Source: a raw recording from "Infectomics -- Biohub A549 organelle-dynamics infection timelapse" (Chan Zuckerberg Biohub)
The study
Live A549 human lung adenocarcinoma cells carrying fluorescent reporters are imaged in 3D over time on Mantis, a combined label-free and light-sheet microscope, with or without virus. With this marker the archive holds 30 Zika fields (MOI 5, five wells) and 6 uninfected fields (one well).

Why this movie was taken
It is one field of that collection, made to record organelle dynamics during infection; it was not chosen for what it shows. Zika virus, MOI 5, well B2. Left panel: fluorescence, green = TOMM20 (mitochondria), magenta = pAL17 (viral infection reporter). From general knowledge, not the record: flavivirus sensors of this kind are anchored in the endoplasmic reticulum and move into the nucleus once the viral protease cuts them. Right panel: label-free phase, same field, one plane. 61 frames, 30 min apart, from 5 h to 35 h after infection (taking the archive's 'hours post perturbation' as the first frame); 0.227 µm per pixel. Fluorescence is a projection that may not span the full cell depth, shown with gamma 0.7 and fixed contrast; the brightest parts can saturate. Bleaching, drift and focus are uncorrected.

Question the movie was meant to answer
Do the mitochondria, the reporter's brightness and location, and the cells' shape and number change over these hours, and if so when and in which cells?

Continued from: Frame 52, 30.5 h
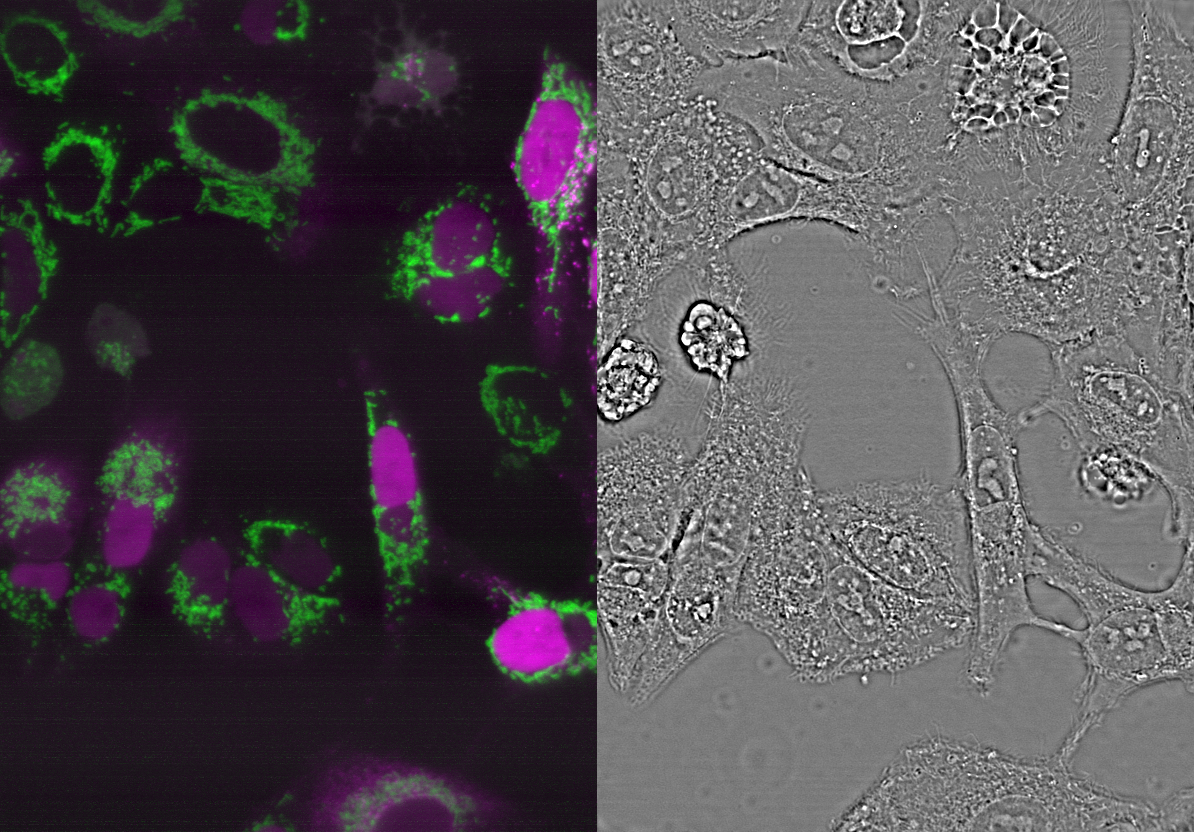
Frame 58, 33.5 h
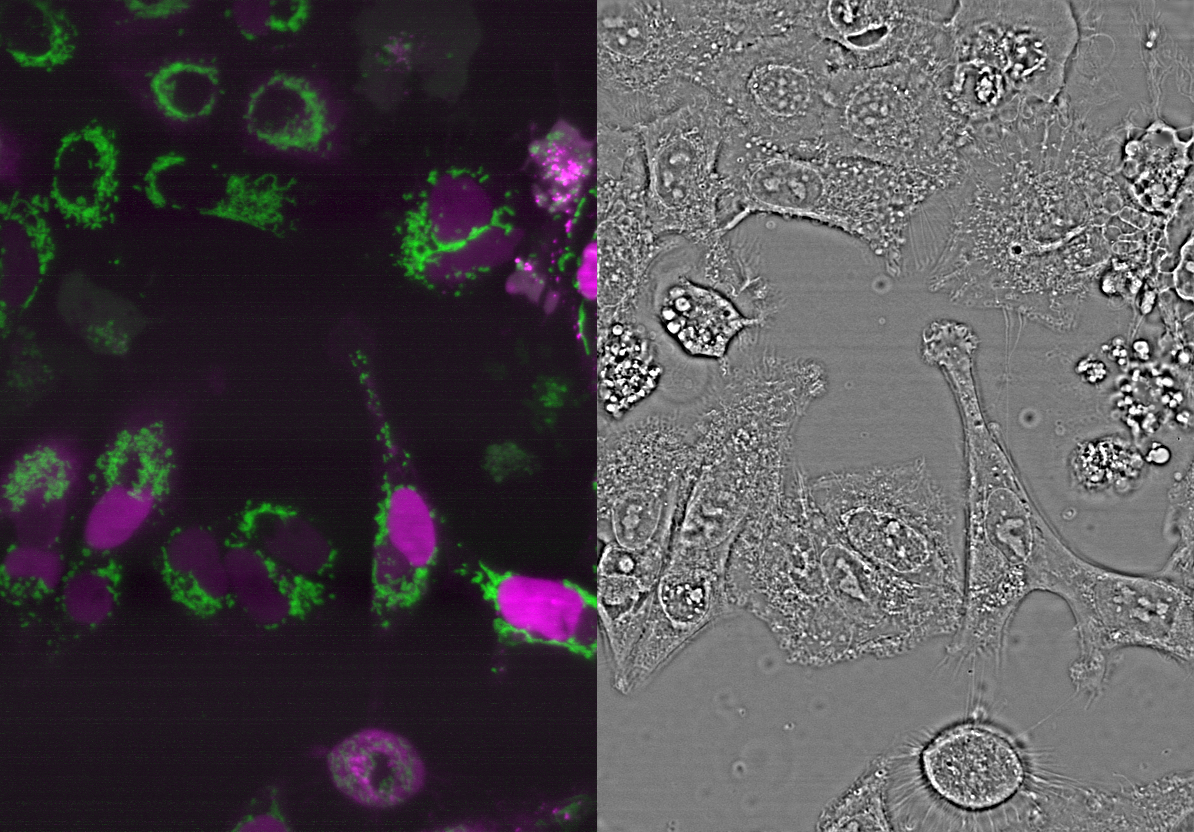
Death now reaches the strongest reporter cells, while reporter-poor cells can either die or divide. The upper-right cell keeps a smooth, filled nucleus and long mitochondria until 31.5 h. At 32.0 h it is collapsing, and by 32.5 h it is a blebbing, fragmented body with reporter in bright clumps, probably because nucleus and membranes are breaking up. Strong nuclear reporter therefore delays nothing for certain, which qualifies my remark that the brightest cells survive. Just below, a reporter-poor cell with a mitochondrial ring at 32.0 h is a cluster of blebs by 32.5 h, its TOMM20 then dim and diffuse. Neither shows the long vacuolated phase of the top cell, so death may take more than one route.

A large upper-left cell divides from 32.5 h, and by 33.5 h its daughters are flat and nucleated. The bottom-edge cell rounds up smoothly at 33.5 h, with scattered mitochondria and reporter around a darker centre: probably mitosis, not yet confirmed. The spindle cell retracts its upper process, then regrows one with a ruffled tip, so it remains motile despite strong nuclear reporter.

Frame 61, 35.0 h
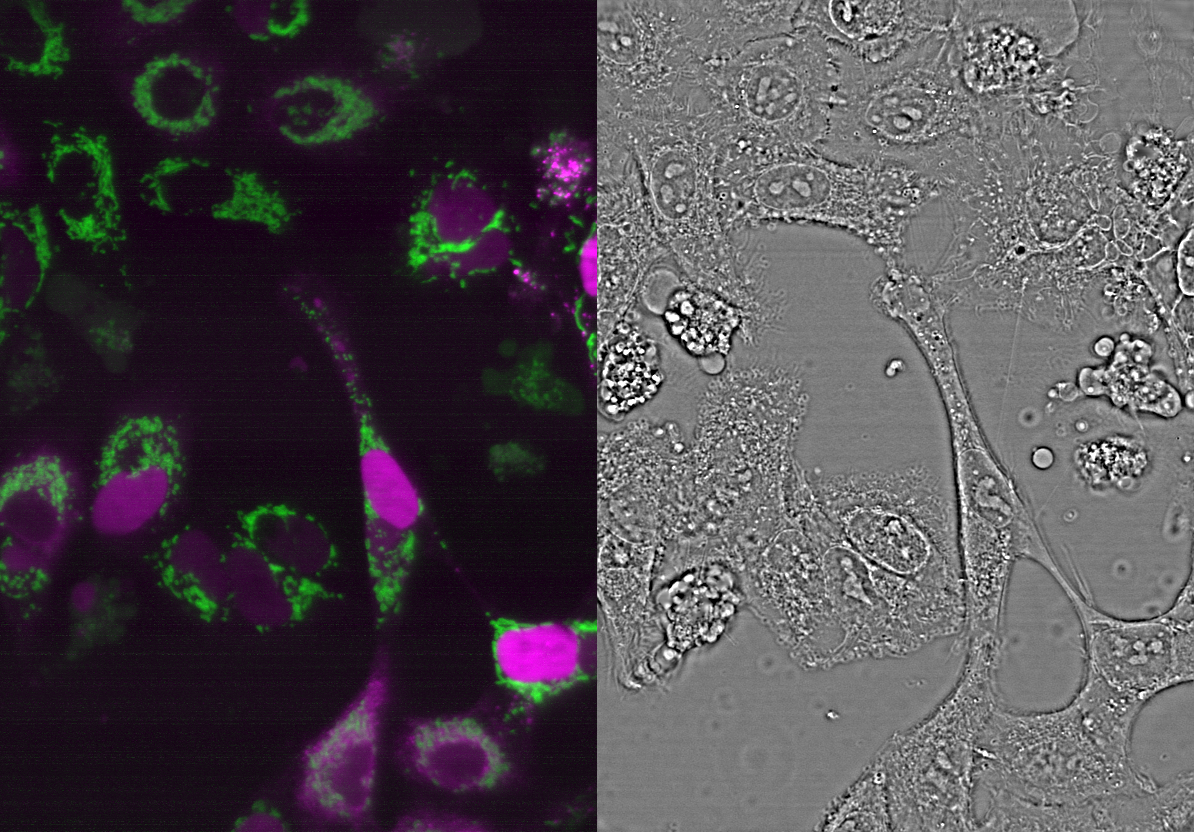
Death and renewal continue side by side to the end. The bottom-edge cell completes mitosis, confirming my reading: by 34.0 h two daughters are already spreading, with mitochondria around re-formed nuclei. Their reporter stays largely cytoplasmic, unlike earlier daughters whose nuclei filled, so envelope re-formation does not always leave a strong nuclear signal. Probably little reporter is being cleaved here.

In the left island, the lower cell, whose reporter had been mainly nuclear since about 12 h, collapses into blebs by 34.0 h without dividing. Within that half hour its filled nucleus is lost, and TOMM20 becomes dim and diffuse, consistent with membrane failure. Death here follows the switch by about 22 h.

The two brightest cells still wholly in view keep smooth, filled nuclei and defined mitochondria. The spindle cell's upper tip reaches the upper island by 35.0 h, while its lower end meets a new daughter; the lower-right cell also extends a mitochondria-bearing process to the daughters. A switched cell can therefore stay alive and motile for some 20 h. Uninfected fields of the same experiment show neither bright, isolated nuclear reporter at this time nor such deaths, so protease cleavage and infection-driven death are the likeliest reading, although no viral protein was stained.

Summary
Mitochondria in these A549 cells are networked in interphase, break up for mitosis and re-form networks in daughters. Until about 12.5 h division and migration dominate, with divisions near 5.5-6, 7.5, 9, 10 and 12.5 h. Reporter fills many nuclei after division, probably through envelope re-formation.

From about 12 to 16.5 h reporter moves into nuclei without mitosis, one cell at a time: first the lower left-island and stretched cells lose cytoplasmic signal, then the spindle cell and other left-island nuclei brighten. The top two-nucleus cell follows by 22.5 h and the upper-right cell by 27 h. If pAL17 is an ER-anchored protease sensor, these cells have probably cleaved it. The bottom-edge cells keep mostly cytoplasmic reporter to 35 h, resembling the uncleaved state.

Death begins at 25 h in a reporter-poor cell and spreads from 27 to 34 h. Dying cells bleb and shrink, and TOMM20 turns dim and diffuse, probably as membranes fail; at least two first fill with large vacuoles. Other cells still divide at 23 and 32.5-34 h, and bright spindle-shaped cells keep migrating.

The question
The movie answers much of it. Reporter shifts into nuclei of non-dividing cells from about 12-14.5 h, earliest in the left-island, stretched and spindle cells, and rises further in the lower-right (formerly stretched) and upper-right cells, although the reporter signal of the field as a whole fades. In the two uninfected fields checked, most nuclei stay darker than their cytoplasm, nuclear signal fades, cells become crowded, and no such deaths or vacuoles appear in the frames examined, so infection is the likeliest cause. Mitochondrial networks show no general collapse: the binucleate cell fragments at 15.5-16.5 h and partly recovers, some switched cells have shorter mitochondria, and lasting loss accompanies death. Divisions add cells early; from 25 h deaths offset them, although cells crossing the field edges prevent a true count. Shape changes most in migrating, dividing, vacuolating and dying cells. The 5.0, 14.5, 23.5 and 35.0 h frames show the sequence. No viral protein was stained, and the controls come from one well.

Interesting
1. Brightness and death are poorly matched, but switching and death are not. The reporter-bearing cells followed to death had all switched first, by very roughly 5 to 22 h, and several had faded again; two of the brightest survive to 35 h. Reporter-poor cells also die and may be infected unseen. I am fairly confident of the order, not of the cause. Test by timing switch and death in many infected and uninfected cells, then staining for viral NS proteins or double-stranded RNA.

2. A round mitochondria-poor zone sits against the nucleus in the spindle cell from 21 h, and later in the lower-right cell. Zika replication vesicles cluster on one side of the nucleus in A549 cells (PMC13288479), but a Golgi or centrosome region would look alike. Confidence is low to moderate. Test with ER, Golgi, centrosome and NS3 markers, or correlative electron microscopy.

3. A pair of daughters probably became one binucleate cell after 10.5 h, and its mitochondria fragmented without mitosis. Failed cytokinesis is fairly likely; a link to infection is a guess. Test with a membrane marker, uninfected binucleate cells and Drp1 inhibition.

